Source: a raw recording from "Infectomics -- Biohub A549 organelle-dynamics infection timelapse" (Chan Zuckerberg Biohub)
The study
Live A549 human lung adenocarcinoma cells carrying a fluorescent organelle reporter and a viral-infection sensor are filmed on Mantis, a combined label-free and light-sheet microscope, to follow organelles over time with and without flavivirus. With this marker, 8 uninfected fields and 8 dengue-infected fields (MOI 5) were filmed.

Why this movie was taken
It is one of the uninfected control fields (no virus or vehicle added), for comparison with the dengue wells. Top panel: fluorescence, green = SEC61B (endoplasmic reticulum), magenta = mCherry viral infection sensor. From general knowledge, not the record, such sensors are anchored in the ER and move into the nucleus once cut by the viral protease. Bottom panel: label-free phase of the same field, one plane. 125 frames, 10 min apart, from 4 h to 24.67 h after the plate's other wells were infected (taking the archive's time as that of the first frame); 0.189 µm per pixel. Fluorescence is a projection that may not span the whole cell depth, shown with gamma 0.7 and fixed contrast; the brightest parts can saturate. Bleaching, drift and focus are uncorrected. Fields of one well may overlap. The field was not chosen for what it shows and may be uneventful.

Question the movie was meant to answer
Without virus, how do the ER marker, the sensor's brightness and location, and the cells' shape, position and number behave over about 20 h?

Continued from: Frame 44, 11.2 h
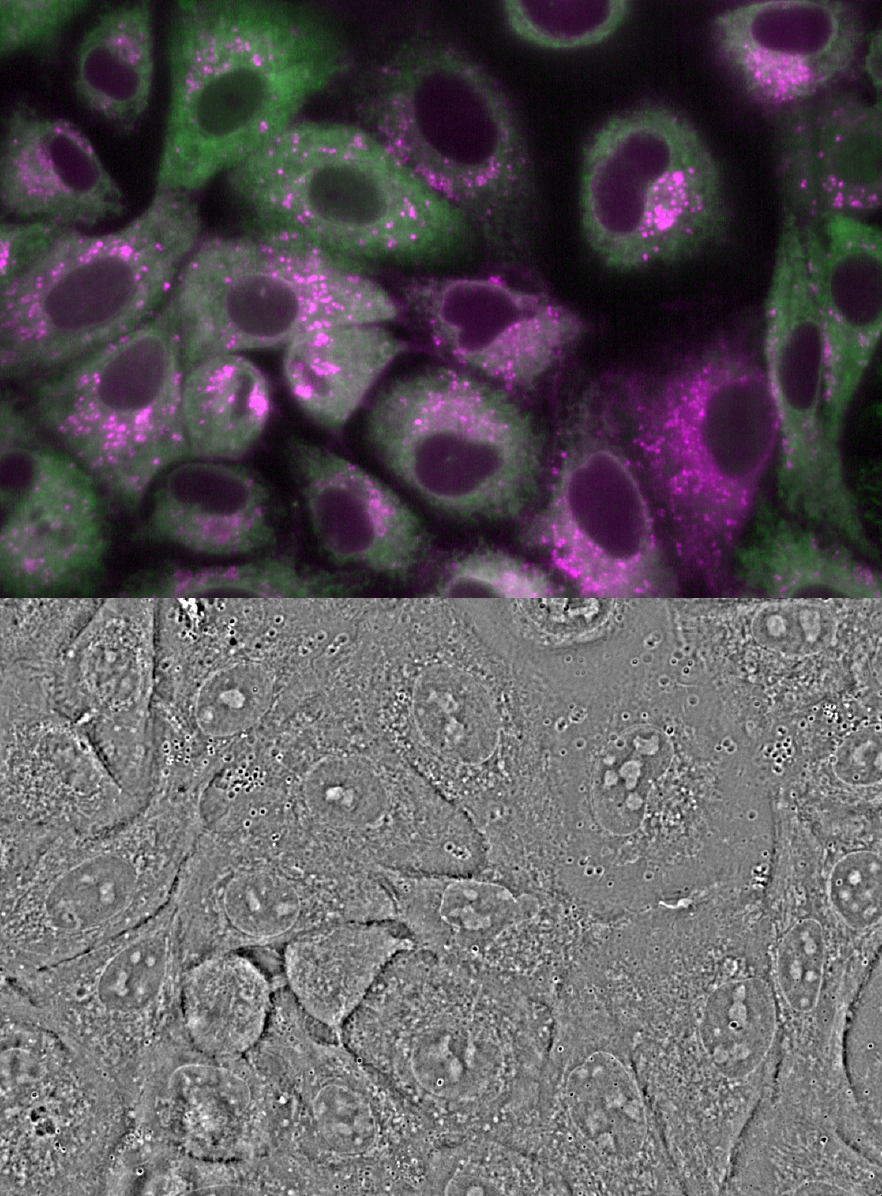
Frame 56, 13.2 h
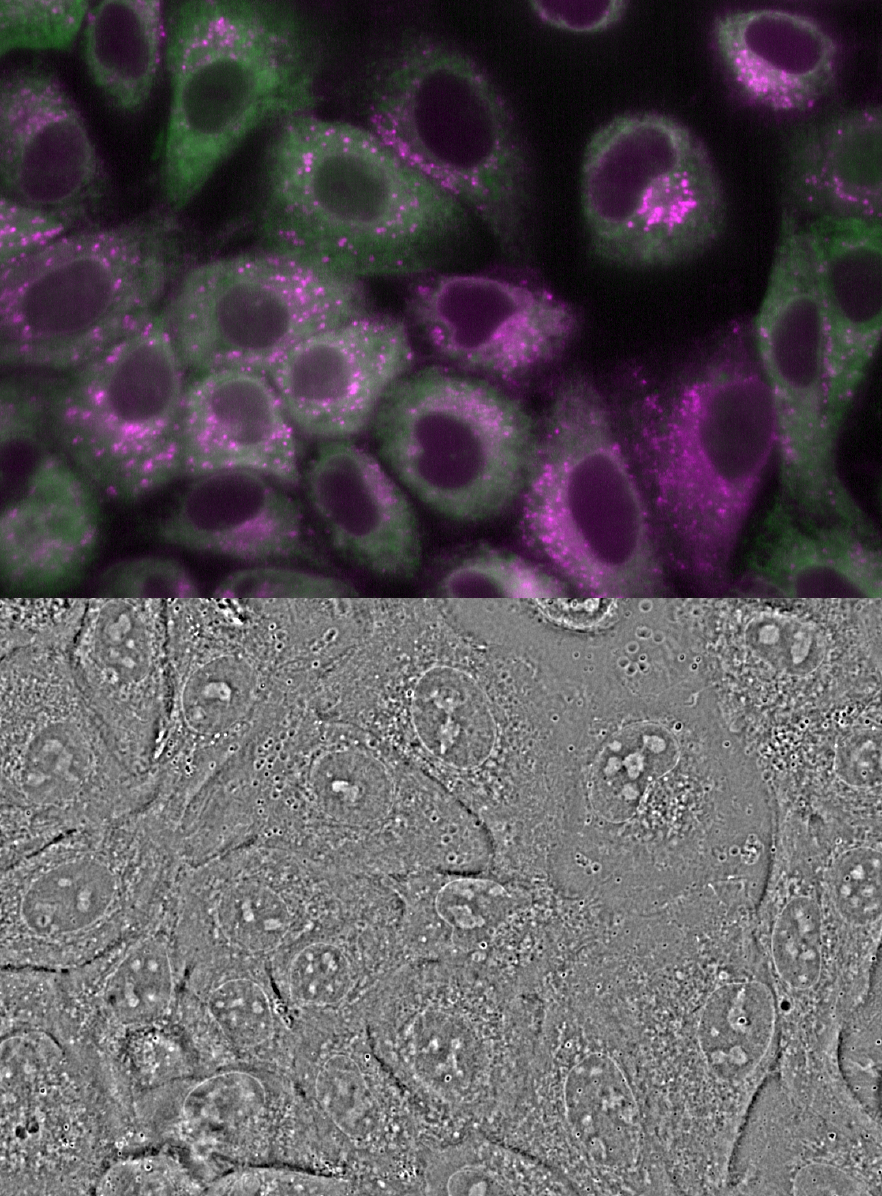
Another cell divides while earlier daughters recover. A cell cut by the lower edge of the field, below the second division's daughters, pulls in its margin at 12.5 h. At 12.8 h it is round, with puncta on either side of a SEC61B-free chromatin area, and by 13.0 h it has become two blebbing cells that flatten by 13.2 h.

The central pair's newest daughters finish returning to interphase, and the sheet closes around them. At 11.2 h they are still compact and separated by a gap. They flatten by about 11.8 h, probably as integrin adhesions and cell contacts re-form. Their nuclei round up more slowly: the left one goes from a narrow bar to a kidney shape at 12.2 h and an oval by 12.5 h, and several nucleoli are now visible in each, consistent with resumed ribosome production.

Sensor puncta leave their dense clusters and surround both nuclei within about an hour, far sooner than in the first pair's lower daughter, so how long the division pattern lasts varies between cells. Diffuse sensor returns to both nuclei, but the tint looks hazier at 13.2 h as puncta blur in several cells, so a depth shift may exaggerate it. The upper-left daughters also spread. The large upper-right cell keeps its juxtanuclear cluster. No death or virus-like nuclear sensor gain is evident.

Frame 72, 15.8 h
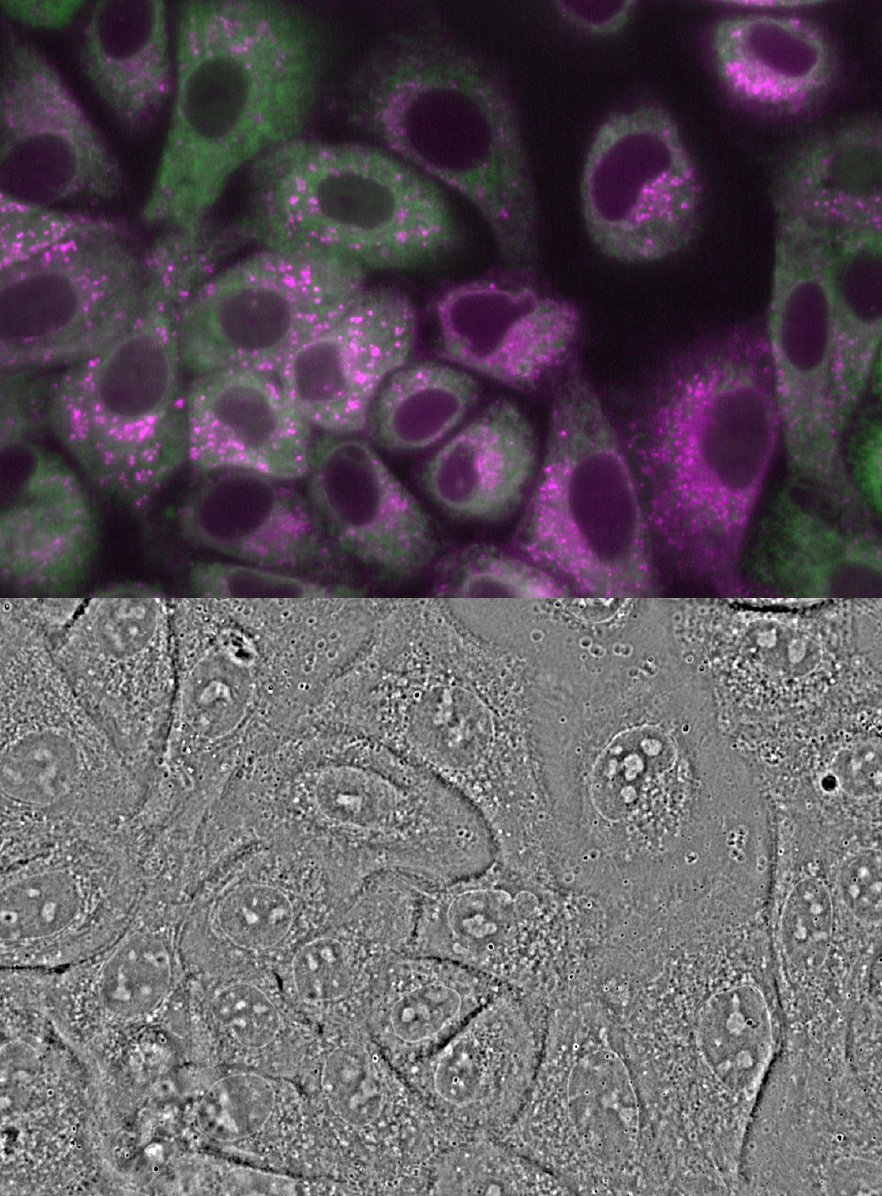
A fifth division fully in view keeps the uninfected sheet growing. The cell just right of the central pair's daughters shows a deepening nuclear fold and hazy outline by 14.0 h, probably late prophase. By 14.3 h it is round and refractile, and at 14.5 h ER and sensor puncta ring a small SEC61B-free chromatin mass that has lost its tint. Two blebbing daughters have separated by 14.8 h, and their narrow nuclei swell into ovals with visible nucleoli by 15.8 h.

Diffuse sensor falls to about half during mitosis, is back at 15.0 h, and in the upper daughter is roughly 1.4 to 1.5 times the mother's level, probably because imported mCherry is concentrated in small, compact nuclei. Such post-mitotic brightening is real but modest; it could mimic only a weak viral signal. The lower daughter's puncta sit mostly beside its nucleus, away from its sister.

The large upper-right cell's tight cluster loosens from about 15.0 h. Puncta in the central daughters look sharper again than at 13.2 h but no coarser than an hour before that, so this is better explained by focus than by lysosome fusion. No death is evident.

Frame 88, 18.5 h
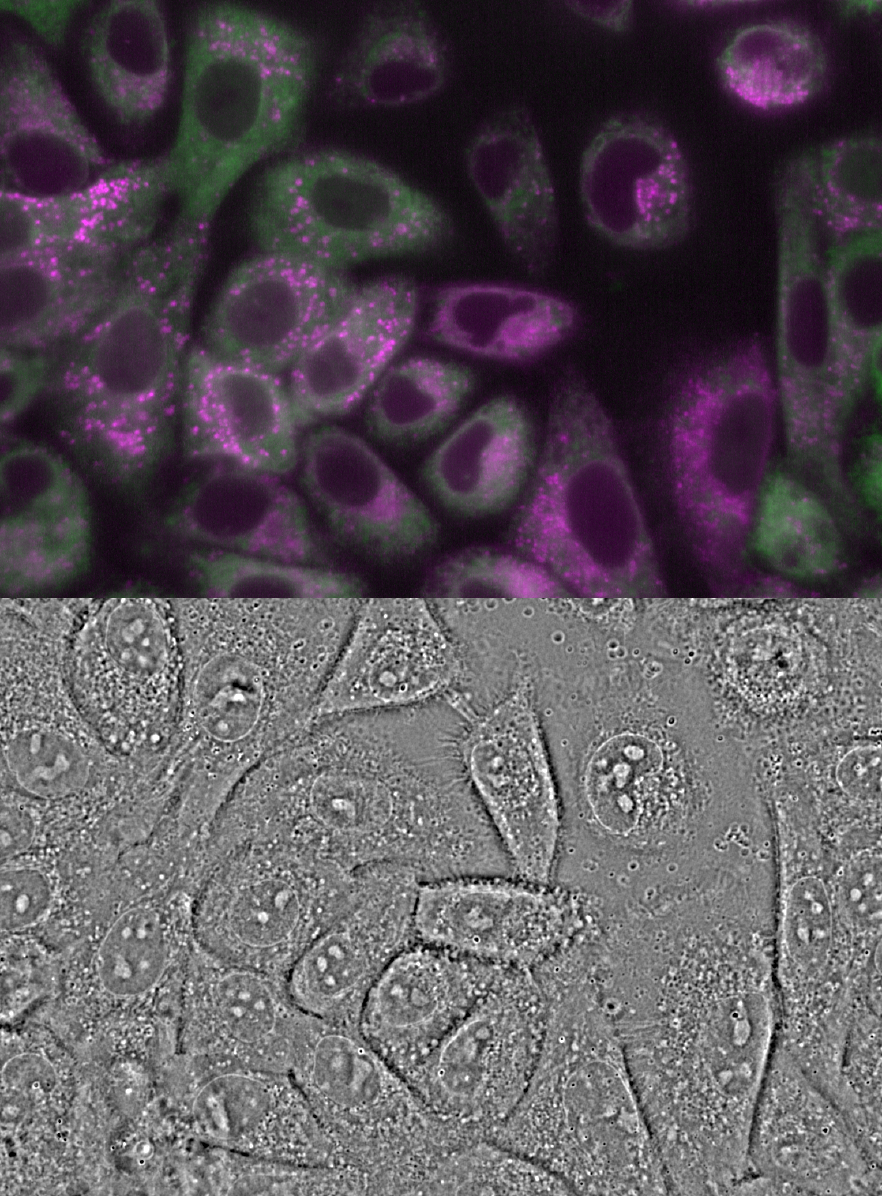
A sixth division in full view continues the uninfected sheet's growth. The spread cell left of the large upper-right cell has an irregular nucleus at 16.3 h that ER invades by 16.5 h. At 16.7 h it is a refractile spindle around ragged chromatin, as in prometaphase; it furrows at 17.0 h and is two round daughters at 17.2 h. These respread but stay joined by a thin bridge, probably the midbody, still visible at 18.5 h, so final separation lags furrowing by more than an hour. In HeLa cells, daughters pulling on the bridge delay its cutting (PMC9730121). Diffuse sensor refills both nuclei, while the daughters cover less substrate than their mother, leaving a gap.

Two cells at the field's edges probably divide too. The SEC61B-rich cell at the lower right is round around chromatin at 17.3 h, blebs at 17.5 h and then respreads. A cell at the left edge rounds at 16.8 h, blebs at 17.2 h and shows a small nucleus by about 18 h.

The fifth division's daughters develop indented nuclei with sensor-rich cytoplasm in the hollows, possibly from centrosomal or organelle pressure. The sensor-rich cell above them contracts into a compact spindle. In the far upper-right cell, granules and sensor spread over the nucleus, but phase still shows its outline and nucleoli, so this is interphase. No death or virus-like nuclear gain is evident.

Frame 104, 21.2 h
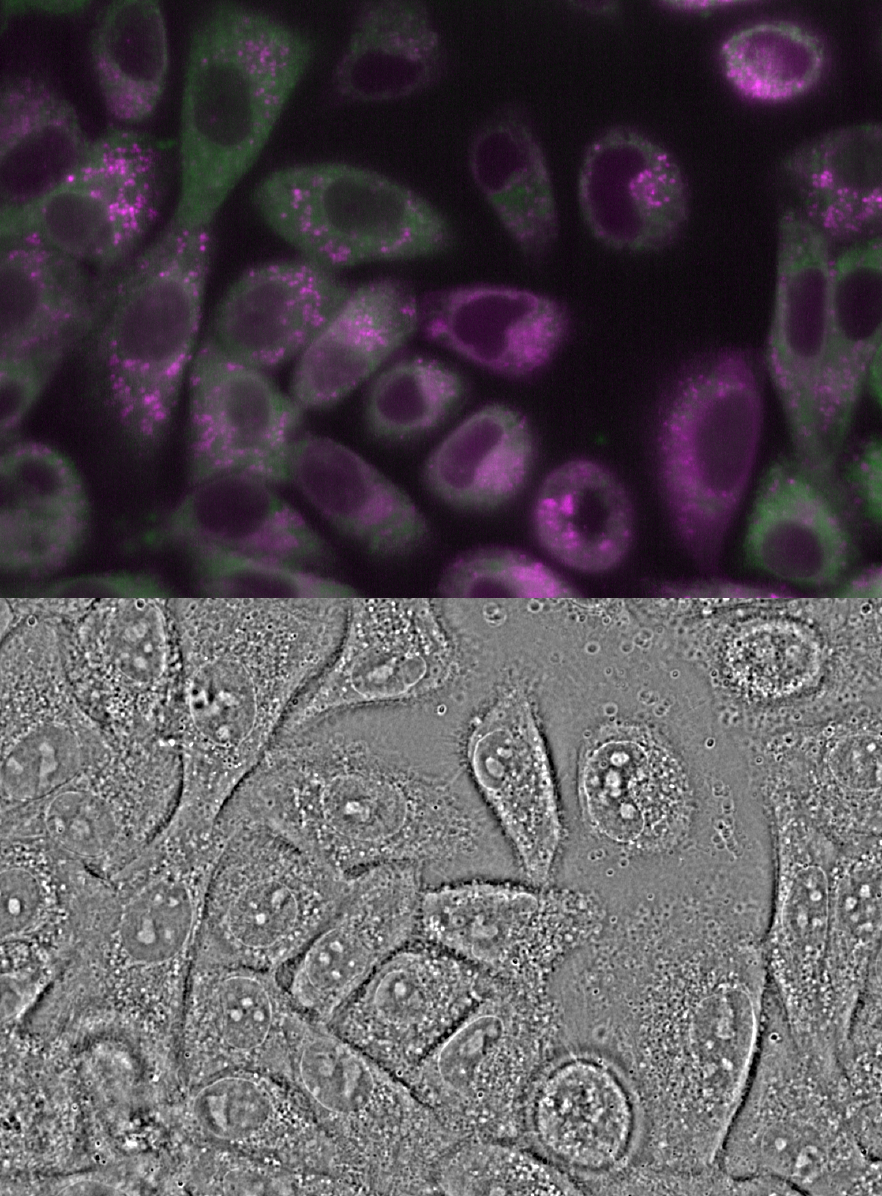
A seventh cell has entered mitosis but has not yet divided. The sensor-rich cell at the lower edge of the gap is still spread around an intact oval nucleus at 20.3 h. Sensor-bearing cytoplasm indents the nucleus at 20.5 h and invades it by 20.7 h, suggesting envelope breakdown, as the margins pull in. At 21.2 h the cell is a refractile sphere, with ER and sensor puncta ringing a small chromatin-containing core, as in prometaphase or metaphase.

The bridge between the sixth division's daughters is still visible at 19.2 h but has come away from one daughter by 19.8 h, roughly two and a half hours after furrowing. The SEC61B-rich cell at the lower right has a small nucleus by 19.0 h, which enlarges to a clear oval by 21.2 h, strengthening the case for a division partly outside the field.

The far upper-right cell stays compact, with granules and sensor overlying a nucleus whose outline and nucleoli remain visible in phase; it is an interphase cell with crowded organelles. Puncta and ER blur together in many cells at 21.2 h, probably from a depth shift rather than reporter loss. No death or virus-like nuclear gain is evident.

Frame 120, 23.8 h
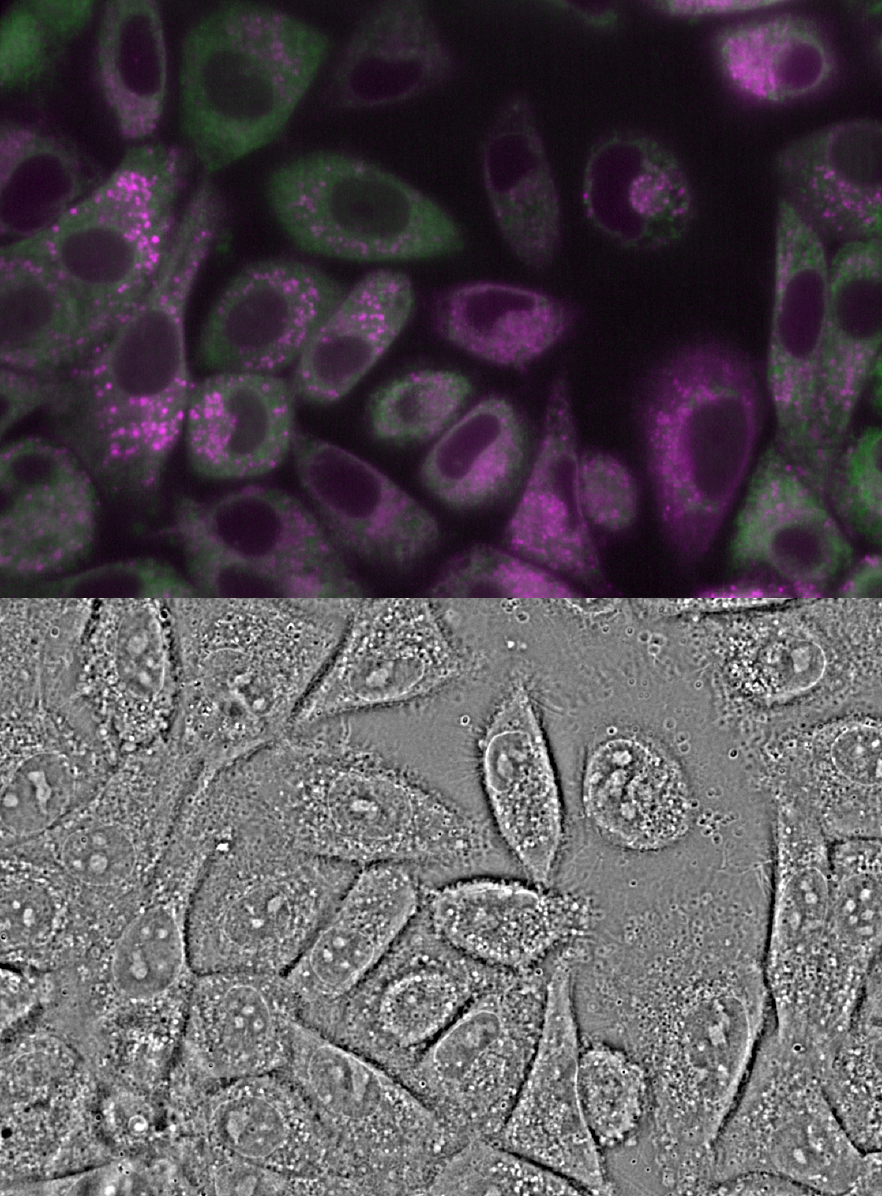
The seventh division finishes, but its daughters recover unequally. By 21.7 h the sphere has cleaved into two cells with blebbing margins, probably from cortical contraction during and after furrowing. By 22.5 h the left daughter is respreading, and it then stretches into a tall triangle reaching the sensor-rich cell above. The right one, smaller from the start, re-forms a round, sensor-tinted nucleus by 22.2 to 22.5 h, so it has completed mitotic exit. It nevertheless stays rounded and rough-edged through 23.8 h, and ER and sensor come to obscure that nucleus. Poor adhesion or cell stress could explain this; nothing yet shows that it is dying.

The far upper-right cell's organelles move aside, leaving a clear oval nucleus with nucleoli and no division. In the large upper-right cell, now isolated and rounded, puncta pack into a ball within the hollow of its C-shaped nucleus, consistent with transport toward the centrosome.

Puncta sharpen across the sheet at 21.7 h, supporting the depth shift. Nuclear sensor stays at baseline.

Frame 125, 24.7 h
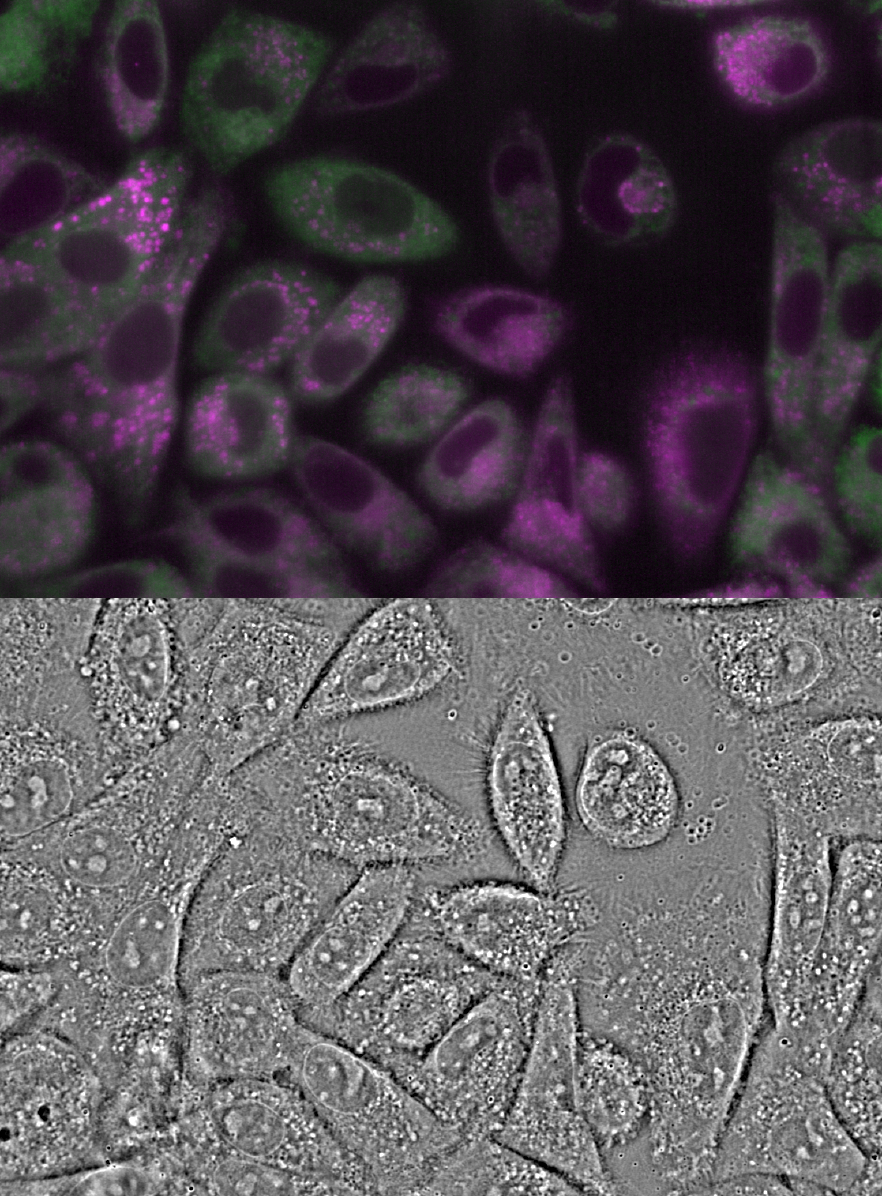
The uninfected sheet ends in mostly quiet interphase, with no new division or clear death over these 50 minutes. The seventh division's daughters remain unequal. The left one stays stretched into a triangle and shows an elongated nucleus above its sensor-rich cytoplasm. The right one is still small and rough-edged almost three hours after cleavage, but it neither shrinks much nor fragments, favouring delayed respreading over death, though stress remains possible.

The large upper-right cell stays isolated and rounded. Its puncta remain packed in the nuclear hollow, so this centrosome-like organization is stable over this interval. Other puncta and nuclear outlines blur and sharpen together, a focus effect rather than ER or lysosome remodelling.

Across about 20 h, seven divisions occurred in full view and about three more at the edges, and the nuclei in view rose from roughly 22 to 30. SEC61B kept outlining interphase nuclei but lost about 70% of its overall signal, against about 40% for the sensor; similar SEC61B loss in other wells points to bleaching or reporter decline rather than anything in these cells. Sensor stayed mainly in cytoplasmic puncta with no consistent change in size. Nuclear tint was lost and regained around mitosis without sustained virus-like accumulation.

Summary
These A549 cells begin as a nearly continuous interphase sheet (4.0 h). SEC61B marks ER around each nucleus, and the uncut sensor sits mainly in cytoplasmic, probably lysosomal, puncta that keep rearranging, likely on microtubules. Seven cells divide in full view, separating at about 5.5, 9.5, 10.8, 11.0, 14.8, 17.2 and 21.7 h. Another divides at the lower edge (13.0 h), and two more probably divide at the left and lower right edges (about 17.2 and 17.5 h). Dividing cells round up as the nuclear envelope opens, and ER surrounds the chromatin. Daughters usually rebuild oval nuclei within about an hour, although the sixth pair stays bridged for roughly two and a half hours. Where followed, faint nuclear sensor fell at envelope breakdown and returned afterwards.

Division did not keep the substrate covered. Many cells become compact and thick-edged, and by about 17 to 18.5 h phase shows open gaps. The isolated rounded cell at 24.7 h is the once widely spread upper-right cell. No clear death occurs.

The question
Largely answered for this field. Sensor location is clearest: puncta stay cytoplasmic, and a faint interphase nuclear tint does not build up; it is if anything lower at 24.7 h than at 4.0 h. In a dengue field from the same plate, many nuclei are already bright by about 11 h, and sampled nuclei at 15.8 h are several-fold brighter than any baseline nucleus here. In another reporter, nuclear signal rose from about 8 h after dengue infection and not in mock cells (PMC9640912). Puncta show no consistent growth. SEC61B keeps outlining interphase nuclei but loses about 70% of its signal, steeply at first, while the sensor loses about 40%. Similar SEC61B loss occurs in another field of this well, another uninfected well and the dengue field, so dim ER alone does not indicate virus. Bleaching, lower expression and depth changes cannot be separated. Cells divide, move and compact; visible nuclei rise from roughly 22 to 30, although cells cross the edges. Another field of this well also becomes compact, but fields of one well are not independent.

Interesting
1. Nuclear sensor tint is lost around envelope breakdown and returns afterwards (5.0–5.8 h), reaching roughly 1.4 to 1.5 times the mother's level at 15.0 h. A soluble mCherry pool could mimic weak infection, though far below the strong dengue signal. I am fairly sure of the cycle, but less sure of the pool. Test with mCherry immunoblots, nuclear FRAP and a cleavage-resistant sensor.

2. The upper-right cell keeps a curved nucleus around clustered organelles from 4.0 to 24.7 h without dividing, while its margin retracts. The puncta loosen at times but regather. Centrosomal pulling could indent the nucleus, perhaps in an arrested or polyploid cell. The association is clear and the cause is a guess. Test with centrosome, LAMP1 and DNA stains, and brief dynein inhibition or nocodazole.

3. Cells lose spread area despite division. The sixth division's daughters remain fringed by fibres beside a gap, and the seventh's right daughter, although it re-formed a nucleus by 22.5 h, stays small and rounded at 24.7 h. Weakened adhesion, nutrient depletion or light stress are possible. I am confident of the gaps, not the cause. Compare with unilluminated and medium-refreshed fields, and stain for paxillin.

